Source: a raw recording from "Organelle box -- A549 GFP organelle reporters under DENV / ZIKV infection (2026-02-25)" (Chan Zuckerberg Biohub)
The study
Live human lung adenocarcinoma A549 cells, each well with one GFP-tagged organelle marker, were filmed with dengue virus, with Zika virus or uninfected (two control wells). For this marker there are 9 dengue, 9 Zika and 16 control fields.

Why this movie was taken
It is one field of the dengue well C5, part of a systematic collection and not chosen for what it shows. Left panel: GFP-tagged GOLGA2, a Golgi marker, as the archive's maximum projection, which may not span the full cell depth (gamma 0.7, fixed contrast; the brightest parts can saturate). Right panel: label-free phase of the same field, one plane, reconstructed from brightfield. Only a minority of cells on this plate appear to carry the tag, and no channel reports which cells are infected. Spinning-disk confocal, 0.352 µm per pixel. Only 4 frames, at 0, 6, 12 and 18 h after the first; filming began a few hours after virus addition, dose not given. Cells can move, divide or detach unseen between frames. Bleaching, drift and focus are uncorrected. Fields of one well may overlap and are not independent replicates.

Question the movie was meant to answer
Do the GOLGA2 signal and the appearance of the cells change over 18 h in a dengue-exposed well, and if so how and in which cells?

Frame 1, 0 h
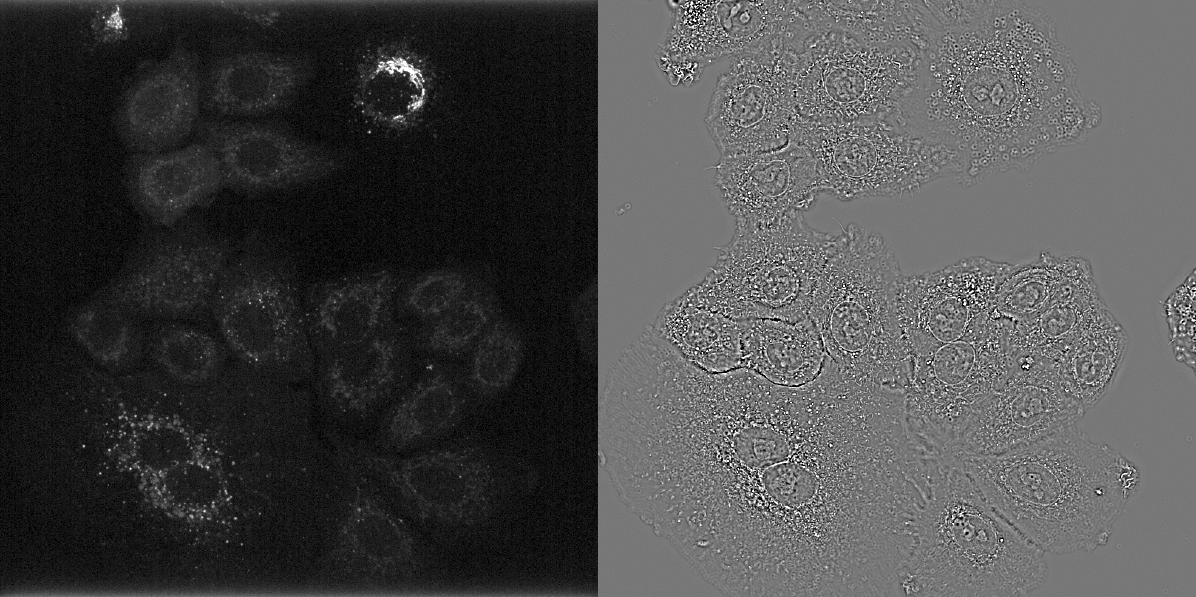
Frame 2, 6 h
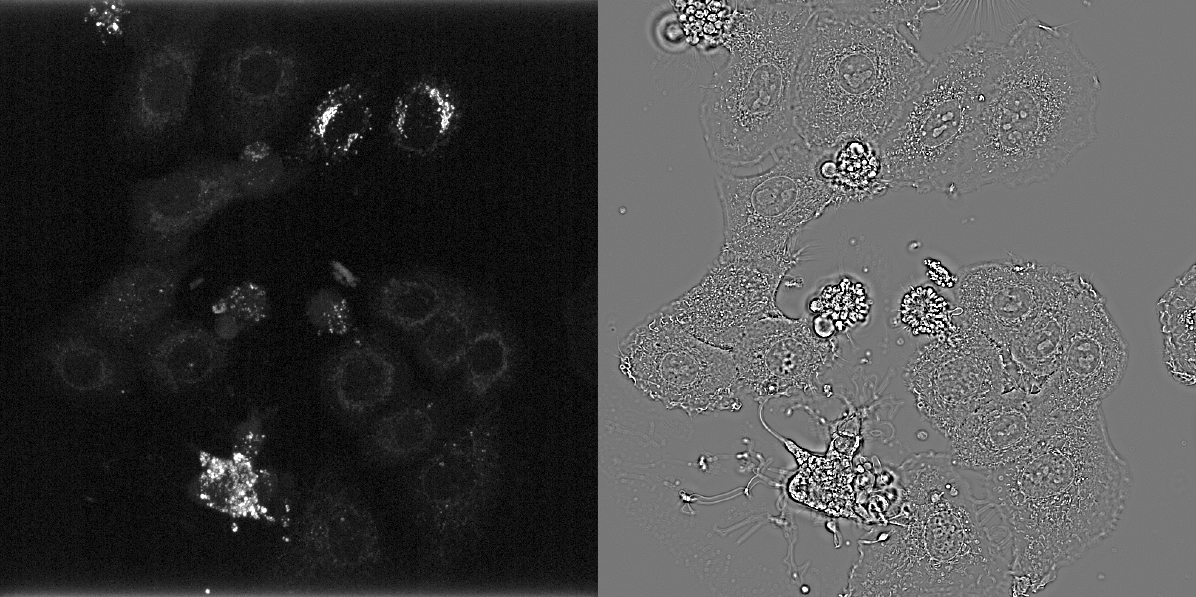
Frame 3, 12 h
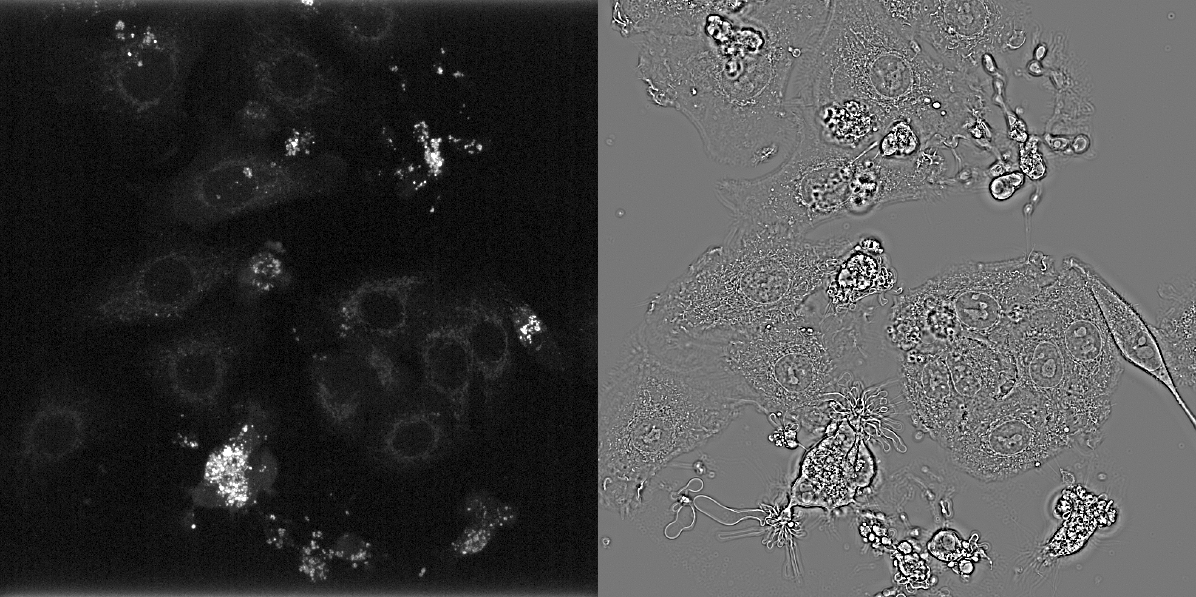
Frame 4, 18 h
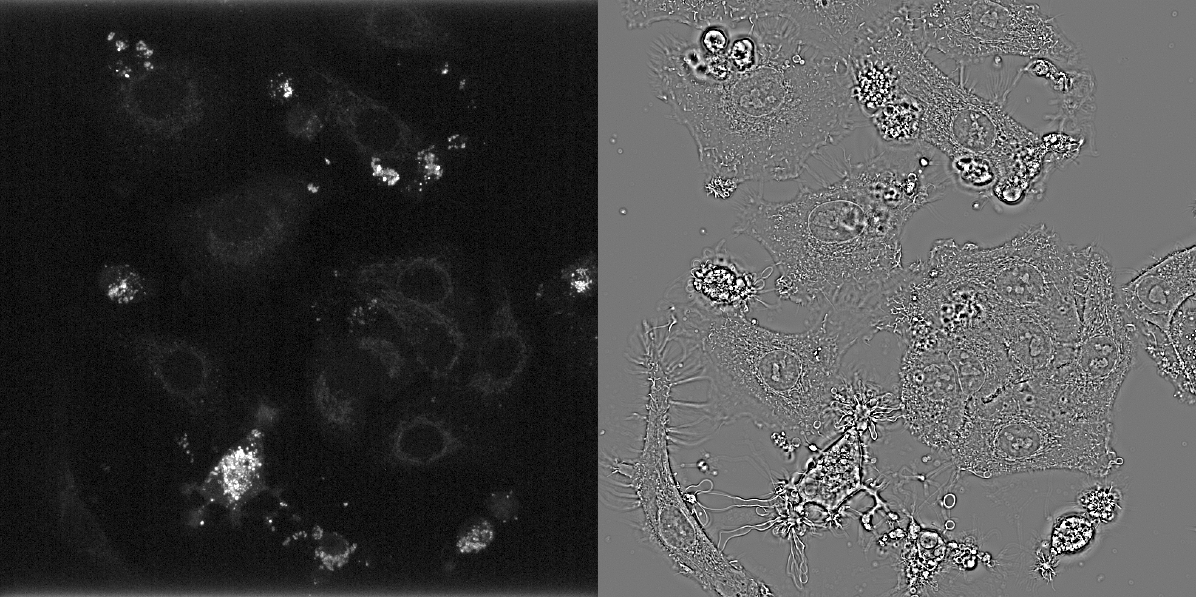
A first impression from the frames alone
Cells richest in bright specks at 0 h were among those collapsed by 6 h. At 0 h most cells show only faint haze. The giant cell has abundant dots, the upper-border cell a bright cluster, and one central cell visibly more specks than its neighbours. By 6 h the first two have collapsed, and a rounded, speckled dying cell lies where the central cell was. Most low-speck cells survive the interval, though others also die. If the specks are autofluorescent lysosomes, as the notes favour, lysosomal load or stress may precede death; if they are tagged Golgi elements, dispersal may precede it. The notes report that speck-rich giant cells in uninfected fields survived, so specks would be a risk marker only in combination with virus or another stress. The sample is very small and the central cell's identity is inferred across a 6 h gap.

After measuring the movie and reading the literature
Specks weakly mark soon-to-die dengue-exposed cells
In one dengue-exposed field three of the four cells with the most glowing dots had collapsed six hours later, but the fourth lived and divided, a second field agreed, a third disagreed, and equally speckled uninfected cells stayed alive, so the dots are not yet shown to foretell death.

No channel here shows infection, the specks cannot be named, and four frames at 6 h spacing cannot time a death. What can be tested is whether speckier cells at 0 h were the ones lost by 6 h.

Most A549 cells in this field show a faint perinuclear green haze with a few dots. Three cells stand out: a giant binucleate cell, a cell cut by the upper border, and a cell left of the right-hand island. By 6 h the first two are collapsed and a rounded corpse lies where the third was. Nineteen scored cells become 15 living and five dead objects after one division, and position-only matching returns the same five deaths. The named cells hold 153, 29 and 16 spots, the other two deaths 9 and 3, and thirteen untagged survivors 0 to 10. So three of the four speckiest cells died. The fourth, a clear tag carrier with 61 spots, lived and divided. The border cell may already have been dying, and the giant's count partly reflects size; without those two the AUC falls to 0.74 at threshold 30, and without the central cell also to 0.62. Collapse brightens peak pixels without more total signal, so a speckled corpse says little about the living cell.

DENV_8 agrees (AUC 0.76 to 0.91 at thresholds 20 to 45). DENV_1 disagrees: two deaths had 1 and 2 spots while untagged cells with 13 and 12 lived. Outside the discovery field p runs from 0.017 to 0.20 at those thresholds, up to 0.27 with tagged cells included, and 0.35 and 0.74 at two lower ones. Untagged cells with at least 8 spots died in 7 of 12 cases against 5 of 58, a cut-off chosen afterwards. All fields are from one well. In two uninfected fields, giants with 41 and 119 spots and ordinary cells with about 19 to 27 lived. In a Zika field the less speckled of two binucleate cells died.

The best reading is that specks mark heterogeneous, large or stressed cells and are only loosely tied to death. A real pre-death state remains possible: the central cell is of ordinary size and looked healthy in phase. Dispersed tagged Golgi is less likely, since most dying cells lack a carrier's compact Golgi (inference). Green lipofuscin autofluorescence is known in senescent tumour cells (PMC5059874). A partial-depth projection could inflate counts in flat cells.

The record has no paper. The nearest print I opened, PMC8648732, shows GM130 dispersal in fixed infected cells without fate. A blind count over all 34 fields, normalised to cell area, would decide it.

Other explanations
1. Specks are an early pre-death state in exposed cells (autofluorescent lysosomes, autophagic vesicles or engulfed debris): about 28%. For: J, DENV_8, and cells that have many specks at 6 h in DENV_1 (21 and 12 spots). Against: DENV_1 at 0 to 6 h; at 6 h in the main field cell G had 11 spots and appeared alive at 12 h, while Q (8) and R (4) were lost; one traced DENV_1 death had only 5 spots while cells with 11 and 7 appeared to live.
2. Dispersed tagged Golgi precedes death: about 12%. For: the marker, and GM130 dispersal known in flavivirus infection. Against: J, K and F lack the bright compact Golgi of clear carriers, and 6 of 6 scored carriers in three dengue fields were alive at 6 h (one further carrier at the DENV_1 border was not scored and could not be followed). A may be a carrier.
3. Misassigned corpses or counting noise alone: about 5%. In the main field the inventory balances and two assignment methods agree; in DENV_8 they differ by one cell.
Projection and display: fixed contrast, gamma inverted before counting, 10-pixel border excluded. A partial-depth maximum projection or focus difference could raise counts in flat or large cells (S especially) and was not testable. Four frames cannot show whether specks rose just before death. Saturation and bleaching do not create the 0 h differences within one frame.

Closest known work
Nearest opened: PMC8648732 (opened passages): dengue and Zika infection disperse GM130 at 48 h post infection. Same: GOLGA2/GM130 and the viruses. Differs: fixed cells with viral antigen label, no fate. Left as new: only the unproved link between speck count in a living cell and its loss within 6 h.
PMC5059874 (opened passages): green lipofuscin autofluorescence accumulates in senescent tumour cells. Same: a plausible source of green specks in giant cells. Differs: no virus, no death prediction.
PMC9640912 (not read beyond the abstract; a keyword lookup found no match): live single-cell ER reporter in dengue infection. Differs: ER, not specks.
PMC12898019 (abstract only): review of pathogen-induced lysosomal permeabilisation and death. Differs: no prior granule count.
PMC5618009 (abstract only): review of apoptosis in flavivirus infection. Differs: no organelle predictor.
PMC4931842 (abstract only): in C. elegans, red autofluorescence correlates with remaining life and blue marks recent or imminent death. Similar idea, different system.

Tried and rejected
Thresholds 10 and 15 admit many weak peaks and were set aside after seeing results (main AUC 0.74 and 0.87; replication p 0.74 and 0.35); they are reported because they go against an association. An earlier thought that position-only fates abolish the replication was wrong: the low thresholds did that, and at threshold 30 it persists (p 0.03). Cell regions are discs around hand-placed centres, not outlines, with a larger disc for S, and I was not blind to fate. Counts were not normalised to cell area. Control and Zika fates were judged by eye, not matched. A 6 to 12 h test was tried but most corpses could not be traced. Two further searches failed because the quota was spent, so absence from print is weakly tested.

